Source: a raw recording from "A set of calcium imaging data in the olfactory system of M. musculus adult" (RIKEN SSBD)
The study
In vivo two-photon GCaMP imaging of the adult mouse olfactory system (sensory neuron cell bodies, their axon terminals in glomeruli, and mitral/tufted cells), comparing activity during nasal airflow and during odors at several dilutions.

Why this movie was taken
It is one of many trials in a series of odors and dilutions; most recordings are narrow strips scanned fast (about 28 Hz) to follow single sniff cycles. It was not chosen for what it shows and may be uneventful. Here the odor is amyl acetate 1:2000 (inferred from the file label), with artificial sniffing at one cycle per 0.6 s (inferred). The field is olfactory bulb glomeruli, probably mitral/tufted cell dendrites (inferred). GCaMP variant and genotype are not recorded. Both panels show the same 509 x 24 µm strip. Top: gray fluorescence. Bottom: dF/F against the mean of 36-41 s: black no change, red +30%, yellow +80%, white +150% or more, blue -25%, cyan -50%. There are 264 frames, 0.106 s apart, each the mean of 3 scans, covering 36.0-63.9 s of a 70 s recording. Odor onset is not recorded; about 43 s is inferred from other trials of the series. Odor offset and sniff times are unknown. No motion or bleaching correction; detector offset not subtracted, so dF/F sizes are approximate.

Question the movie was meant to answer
Does fluorescence along the strip change around the inferred odor time or with the sniff cycle, and if so where, when and in which direction?

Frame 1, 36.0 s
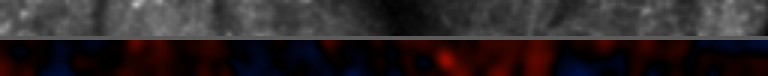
The strip most likely crosses several glomeruli of the olfactory bulb, the roughly spherical knots where axons of sensory neurons sharing one odorant receptor excite the apical dendrites of mitral and tufted cells. Brighter, finely mottled patches of GCaMP-filled neuropil, probably those dendritic tufts, are separated by darker gaps. The widest gap, near the middle, could be a blood vessel or unlabelled periglomerular tissue.

GCaMP brightens when calcium enters through voltage-gated channels and glutamate receptors, so it reports depolarization and spiking with a lag. Each inhalation can drive these cells even without odor, because many sensory neurons also respond to airflow pressure [PMC8007577], while periglomerular and granule cells inhibit them. Amyl acetate should add excitation in glomeruli whose receptors bind it, and it may suppress others or shift their timing within the sniff.

For now the network is probably in its pre-odor, airflow-only state. Calcium departs only weakly from the baseline mean: the dim neuropil just across the wide gap is raised by about 7%, reaching 20% at one spot, and other stretches are within a few percent of it. That patchiness could be ongoing or sniff-driven activity, but noise and slight tissue movement could also produce it, and one frame cannot separate them.

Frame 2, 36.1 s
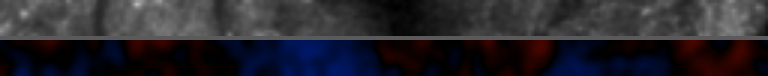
Calcium-dependent fluorescence falls in the neuropil on one side of the wide gap, from near baseline to about 6% below it, while the raised territory across the gap loses most of its excess and keeps only a weak patch at its far edge. Neuropil near the far end of that side instead rises slightly. Neighbouring territories therefore do not change together, as would be expected if glomeruli with different receptor inputs peaked at different phases of the airflow cycle.

One step of 0.1 s is only about a sixth of the presumed sniff, and a broad fall this quick is near the limit of how fast many GCaMPs lose calcium. Decay after an earlier inhalation is possible, but so is tissue moving slightly in depth: the bright spot within the dimmed neuropil keeps its lateral position, which argues against sideways shift but not against focus change. Only recurrence at 0.6 s would favour sniff-driven activity, and nothing here suggests odor.

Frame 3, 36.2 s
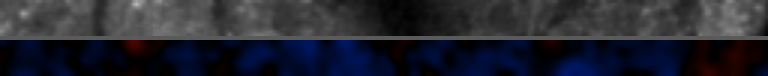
Calcium now sits slightly below its baseline mean in most of the neuropil. The territory across the wide gap, raised at the start, has lost its last excess and joined the dip, about 3% below baseline, and the neuropil on the other side is about 5% below. The far-end territory beyond it stays weakly raised, and its limit roughly follows the edge of the brighter neuropil there, as expected if one glomerulus with its own receptor input keeps its calcium longer.

The shared low weakens my earlier emphasis on neighbours changing independently: most territories may be falling together, a step or so apart. Mitral and tufted dendrites probably are between inhalations, with airflow drive withdrawn and calcium being cleared. A small focus shift could also dim much of the strip while brightening one part, and the changes remain close to frame-to-frame noise. A rebound within the next few frames, then repetition at 0.6 s, would favour the sniff cycle.

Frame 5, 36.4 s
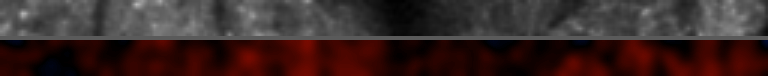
Calcium rebounds across most of the strip, from slightly below the baseline mean to roughly 3-10% above it, probably because a new inhalation is driving the sensory axons that excite the mitral and tufted dendrites. The rise is staggered. Neuropil on the side of the wide gap that dimmed first recovers first, while tissue just across the gap and the outermost territory on the leading side are still low. About 0.1 s later the territories across the gap rise too, and the outermost one follows only weakly.

If the same side leads both the fall and the rise, its glomeruli may be tuned to an earlier phase of airflow, as known from other bulb recordings. The rebound I asked for has come, which makes a sniff cycle more plausible, but only repetition at 0.6 s can confirm it. Puncta beyond the gap also look sharper, so tissue moving back into focus may contribute. Odor is not expected yet.

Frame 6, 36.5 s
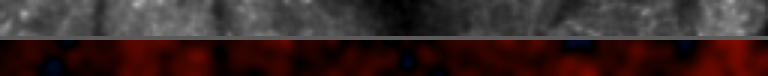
The rebound is already ending in part of the leading side but persists elsewhere. Neuropil beside the wide gap there drops from roughly 9% above the baseline mean to about 4%, probably because airflow drive has passed its peak and calcium is being cleared or local interneurons are inhibiting the dendrites. A territory farther out on that side stays raised at about 8%, while the far-end territory across the gap climbs to about 11%. The tissue between is patchy, with small areas at or just below baseline.

The late far-end rise fits glomeruli with different receptor inputs reaching their peaks at different phases of the sniff, although one rise cannot show that this territory follows the sniff at all. The split within the leading side weakens my suggestion that the whole side leads. A bright punctum in the dimming neuropil keeps its lateral position, so sideways movement is unlikely, though focus change is not excluded. These differences are only a few percent. If sniffing sets them, the broad low should return around 36.8 s.

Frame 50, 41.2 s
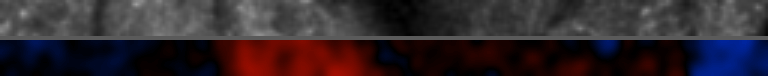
The mitral/tufted tufts still appear to follow airflow, and the glomerular territory beside the wide gap now does so most clearly. Over one cycle, its calcium falls from about 9% above the baseline mean to about 7% below, then climbs in roughly 0.2 s to about 14% above it. Across the gap, the fall and the weaker rise come about 0.1 s later, as expected if receptor input or local inhibition sets a different sniff phase. The swings have repeated every 0.60 s since the low at 36.2 s, eight cycles ago, which makes the sniff explanation strong.

I treated the leading side too much as one unit: the territory next to it follows weakly, about 0.1 s late, and the outermost hardly modulates.

The far-end territory runs on a slower, irregular course of its own. It stayed about 10% raised until 37.2 s, fell, was raised again from about 39.1 to 39.7 s, and now sinks to about 12% below baseline. Such reversals within its own border are not bleaching or steady drift. They could be spontaneous activity of that glomerulus; in rat bulb, spontaneous mitral/tufted firing persists when sensory axon conduction is blocked [PMC3166066]. Odor is probably not yet present.

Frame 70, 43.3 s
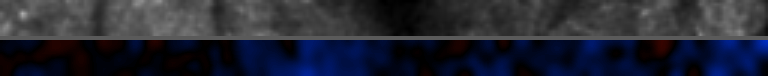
The mitral/tufted tufts still follow airflow through the inferred odor time, with no added response to amyl acetate yet. Calcium in the territory beside the wide gap jumps from about 7% below the baseline mean to 8% above it in roughly 0.1 s, peaks near 9%, then falls over the next 0.3 s to about 7% below. That peak is no higher than the one at 41.2 s, and the low at 42.8 s falls three 0.6 s cycles after the one near 41.0 s, so the sniff explanation holds.

Across the gap, neuropil again rises about 0.1-0.2 s later and fades later, which supports a fixed phase difference between glomeruli. The outer leading territories barely modulate.

The far-end territory stays about 7-10% low for the whole cycle. Because this depression predates the inferred odor, odor-driven inhibition is an unlikely cause; it looks like another trough of that glomerulus's slow, irregular activity. The odor may simply not have reached the epithelium.

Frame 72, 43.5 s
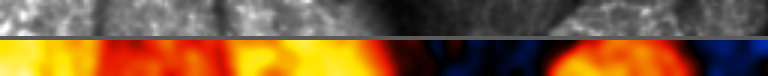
Amyl acetate has very probably reached the epithelium: sensory axons are now strongly exciting several glomeruli, and their mitral/tufted tufts are filling with calcium. Within about 0.2 s the outermost leading territory and the one beside the wide gap go from near or below baseline to roughly 75-85% above it, at least five times the recent airflow peaks. The territory between them reaches only about 35-40%. Across the gap, a dome-shaped glomerulus starts weakly and reaches about 50%, which could mean later or simply weaker drive.

The rise starts near the next expected inhalation, about 0.6 s after the low at 42.8 s, so odor probably entered with that sniff. The steps follow glomerular borders and puncta brighten in place, arguing against focus change.

The outer leading territories barely followed airflow yet now respond, the outermost as strongly as any, so weak airflow coupling did not mean weak input. Tissue just across the gap stays near baseline and the far-end territory remains about 6-9% low, without clear new inhibition.

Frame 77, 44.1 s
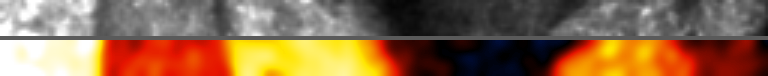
Odor drive now follows the sniff in the leading glomeruli, on top of calcium that outlasts each inhalation. The territory beside the wide gap peaks near 95% at 43.6 s, decays to about 60% by 44.0 s, then jumps back to about 95%, roughly 0.6 s after its first odor rise. Its mitral/tufted tufts were probably re-excited by the next inhalation before they had cleared their calcium. The outermost territory climbs to about 140%, dips only to about 130% and then rises again past 140%, suggesting stronger or longer receptor input, although slow GCaMP decay would also flatten its sniff modulation.

The dome-shaped glomerulus reaches 80-90% at 43.6-43.9 s, so its weak start was partly lateness. It is still falling as the territory beside the gap rebounds; with its airflow lag of about 0.1 s its own second rise would be due next.

The far-end territory climbs from about 6% below baseline to 15% above within 0.4 s, and stays up while the dome falls, so it is not simply stray light from that neighbour. Late, weak odor excitation is possible, but it made rises of 11-12% on its own before odor, so the timing may be coincidence.

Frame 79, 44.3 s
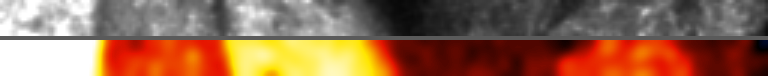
The second odor-driven inhalation has loaded more calcium into two of the leading glomeruli but has not re-excited the dome-shaped one. The tufts beside the wide gap reach about 113% above baseline at 44.2 s, higher than their first peak, and are just starting down. The outermost territory now passes the 150% display ceiling throughout, so its sensory input probably adds from sniff to sniff. The glomerulus between them holds near 35-40%, below its own first peak of about 50%, so its drive is already weakening.

The dome instead keeps falling, from about 60% to under 40%. With its usual lag of about 0.1 s it should already be rising. Odor may delay its drive further, or interneuron inhibition or receptor adaptation may be weakening its second response.

The dim tissue between gap and dome climbs from baseline to about 11% above, as it did late in airflow cycles. Because the dome is fading, its stray light cannot explain this; it probably still follows airflow, with some diffuse out-of-focus fluorescence possible. The far-end territory barely changes.

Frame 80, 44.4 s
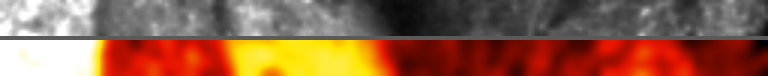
The second odor-driven excitation has passed its peak beside the wide gap, where tuft calcium slips from about 105% to 85% above baseline. That second peak came at 44.2 s, a little under 0.6 s after the first, so sensory drive there still weakens between inhalations even with odor present. The glomerulus between it and the outermost territory falls too, from about 40% to 30%. The outermost one stays at or just under the display ceiling, though its unscaled fluorescence has also begun to fall.

The dome-shaped glomerulus still shows no second rise. Its flank toward the gap drops from about 30% to 15-20% while patches of its core hold near 35-40%. Its usual 0.1 s lag no longer explains the missing response, which makes inhibition or weakened receptor input more likely, though neither can be seen directly. In other recordings, glutamate input to these dendrites can itself adapt or be suppressed over successive inhalations of odorant [PMC8059884]. The dim tissue next to it reaches about 15%, its highest so far, 0.2 s after the peak across the gap. That is close to its airflow lag, so it is probably still responding to each inhalation.

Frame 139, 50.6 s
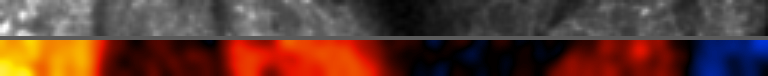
Sniff-driven excitation continues in the odor-responsive glomeruli, but on a lower calcium plateau than six seconds ago. Tufts beside the wide gap peak near 54% above baseline at 50.2 s, fall to about 16% by 50.5 s, then rebound to roughly 34%. This swing of nearly 40 points is more than twice the airflow swings, so each inhalation still carries odor drive; both the plateau and the swing have shrunk since the first sniffs. Receptor adaptation, interneuron inhibition or falling odor concentration could cause this.

The outermost territory now cycles between about 65% and 90%, and the glomerulus next to it has faded to about 10-15%.

The dome-shaped glomerulus rises to about 43% at 50.3 s, then drops to about 16%, again lagging by about 0.1 s. It had been rhythmic again since 44.9 s, so only one response was missed, and its phase lag survives.

The dim tissue just across the gap swings by about as much as before odor, so it follows airflow with little added amyl acetate response.

The far-end territory is 5-10% below baseline after another brief rise at 48.0 s. Its rises and falls keep their irregular pace through the odor, so neither the early excitation nor this low need be due to odor.

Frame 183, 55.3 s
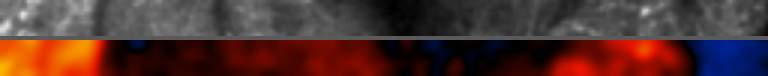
Twelve seconds after the inferred odor arrival, the responsive glomeruli still combine sniff-driven excitation with a raised calcium floor. Tufts beside the wide gap climb from about 13% above baseline to 41% in one 0.1 s step, peak near 50% at 55.0 s, then return to 12% over 0.3 s. This nearly matches their range near 50 s, so decline there has largely levelled off. The outermost territory has lost more, now cycling between roughly 45% and 75%, so adaptation or inhibition probably differs between glomeruli. A brief afterresponse now seems less likely than continuing odor input, although slow drift could raise the floor.

The dome-shaped glomerulus rises about 0.1 s later to about 40%, keeping its lag.

The dim tissue beside it is lowest, about 6% below baseline, as the tufts across the gap rise, then reaches 5% above at 55.2 s as they fall. This late rise has recurred with every sniff at its pre-odor size, which suggests airflow input rather than stray light. The far-end territory stays about 10% low, with little sniff modulation.

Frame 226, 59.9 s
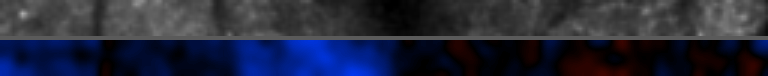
Odor drive has ended in the responsive glomeruli, but airflow still reaches the bulb. The last odor-sized rise came at about 55.0 s; when the next was due, near 55.5 s, the tufts beside the wide gap and the outermost ones went on falling, so odor lasted about 12 s. Only the glomerulus between them rose then, briefly to 15%, a small offset response, or a stronger one to airflow alone. The outermost tufts took until 56.6 s to lose their elevation and now sit about 8% below baseline.

The tufts beside the gap fell to about 20% below baseline by 57 s and now stay 15-19% low, with sniff ripples of only a few percent. That is under their airflow troughs of 6-10%, so they have lost resting calcium as well as peaks. Reduced receptor input is plausible, as output tufts stay habituated after long odor in other work [PMC4585128]; lingering inhibition is another possibility. Other territories are less affected, which argues against general bleaching.

The dome-shaped glomerulus dipped 11% below baseline until about 56.7 s, then resumed a 0.6 s rhythm of nearly its airflow size, and the dim tissue just across the gap does the same. Sniffing therefore has not stopped.

The far-end territory moves from about 20% low at 58.3 s to 5% high at 59.4 s, continuing its slow fluctuation.

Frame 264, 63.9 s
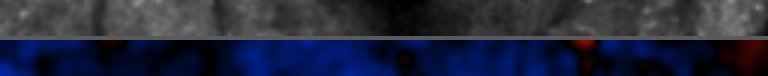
Airflow drive persists after odor, but it excites the tufts beside the wide gap much less than before. Their calcium sinks from about 7% to 15% below baseline between 63.4 and 63.8 s, then recovers to about 10% below. This low falls 21.0 s after the one at 42.8 s, or 35 presumed sniffs, and shallow swings have kept the 0.6 s rhythm throughout the last seconds. Their airflow peaks reached 5-14% above baseline before odor; the swing is now about a third as large, yet their level has crept up from about 20% below at 57 s. Slow recovery from receptor adaptation or lingering interneuron inhibition would fit. The outermost tufts stay about 7% low.

The dome-shaped glomerulus peaks near 7% at 63.5 s, about 0.1 s after the tufts across the gap, so its airflow response has largely returned with its lag. The far-end territory rises from about 19% below baseline at 62.0 s to 10% above at 63.6 s. This resembles its irregular rises before and during odor, so it is probably spontaneous activity in that glomerulus rather than release from odor suppression.

From 63.6 s one punctum at the dome's edge stays 15-20% raised while the dome fades: perhaps a single active process, or one shifting into view.

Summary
Each glomerulus pools axons from sensory neurons sharing one receptor; these excite mitral/tufted dendrites, probably the GCaMP-filled tufts here. Before odor, tufts beside the wide gap swung from about 7% below to 5-14% above baseline every 0.60 s, probably with inhalation. The dome-shaped glomerulus and the dim tissue just across the gap followed about 0.1 s later.

At about 43.4 s, amyl acetate probably arrived with an inhalation. The outermost territory passed 150% by 44.3 s, the one beside the gap reached about 113% at 44.2 s and the dome about 90% at 43.7 s, while the territory between the first two reached 50% and faded within a second. Responses then declined, with sniff swings on a raised calcium floor.

The last odor-sized rise came at 55.0 s, so odor drive lasted about 12 s, or 20 sniffs. The outermost territory returned to baseline by about 56.6 s. Tufts beside the gap fell to 15-20% below, under their airflow troughs, and recovered only slightly by 63.9 s.

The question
Yes to both. At 43.4-43.5 s, fluorescence rises within glomerular borders in the three leading territories and the dome, close to the inferred onset, and it falls from about 55.1 s. No clear decrease appears during odor; the decrease comes afterwards, mainly beside the gap, with a brief dip in the dome.

A 0.60 s rhythm runs before, during and after odor. Beside the gap its swing more than doubles with odor, then shrinks to about a third of its pre-odor size. In the dome it roughly triples and returns nearly to normal. Lags between territories stay at about 0.1-0.15 s. Without recorded sniff times, their true phase remains unknown.

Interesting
1. Airflow and odor sensitivity separate. The outermost territory barely followed airflow yet responded most to odor, while the dim tissue just across the gap followed every sniff and hardly changed with odor. Their receptor neurons may differ in pressure sensitivity and in amyl acetate binding. Moderately sure, from one trial. Test: vary airflow and odor concentration independently while imaging axon terminals and tufts.

2. Odor dynamics differ between glomeruli. The dome missed its second rise (44.1-44.4 s) but was rhythmic again from 44.9 s, and the territory between the leading two faded early yet rose briefly to 15% at 55.5-55.6 s, after odor drive ended elsewhere. Adapting input is possible, since glutamate onto these dendrites can facilitate, adapt or be suppressed over successive sniffs [PMC8059884]; interneuron inhibition is another. Low confidence for single-cycle events. Test: align repeated trials to sniff times, image glutamate and axon terminals, and block GABA receptors locally.

3. The far-end territory fluctuates irregularly by 10-20% over seconds, before, during and after odor, largely apart from the sniff and sharply bounded by its own border. Its rise at 43.9-45.0 s therefore cannot be credited to odor. Spontaneous activity within that glomerulus is likely; movement is less so, because its puncta stay in place and equally sharp. Moderately sure of the fluctuation, less of the cause. Test: blank trials, a calcium-independent reference label, and blocking sensory axons locally.

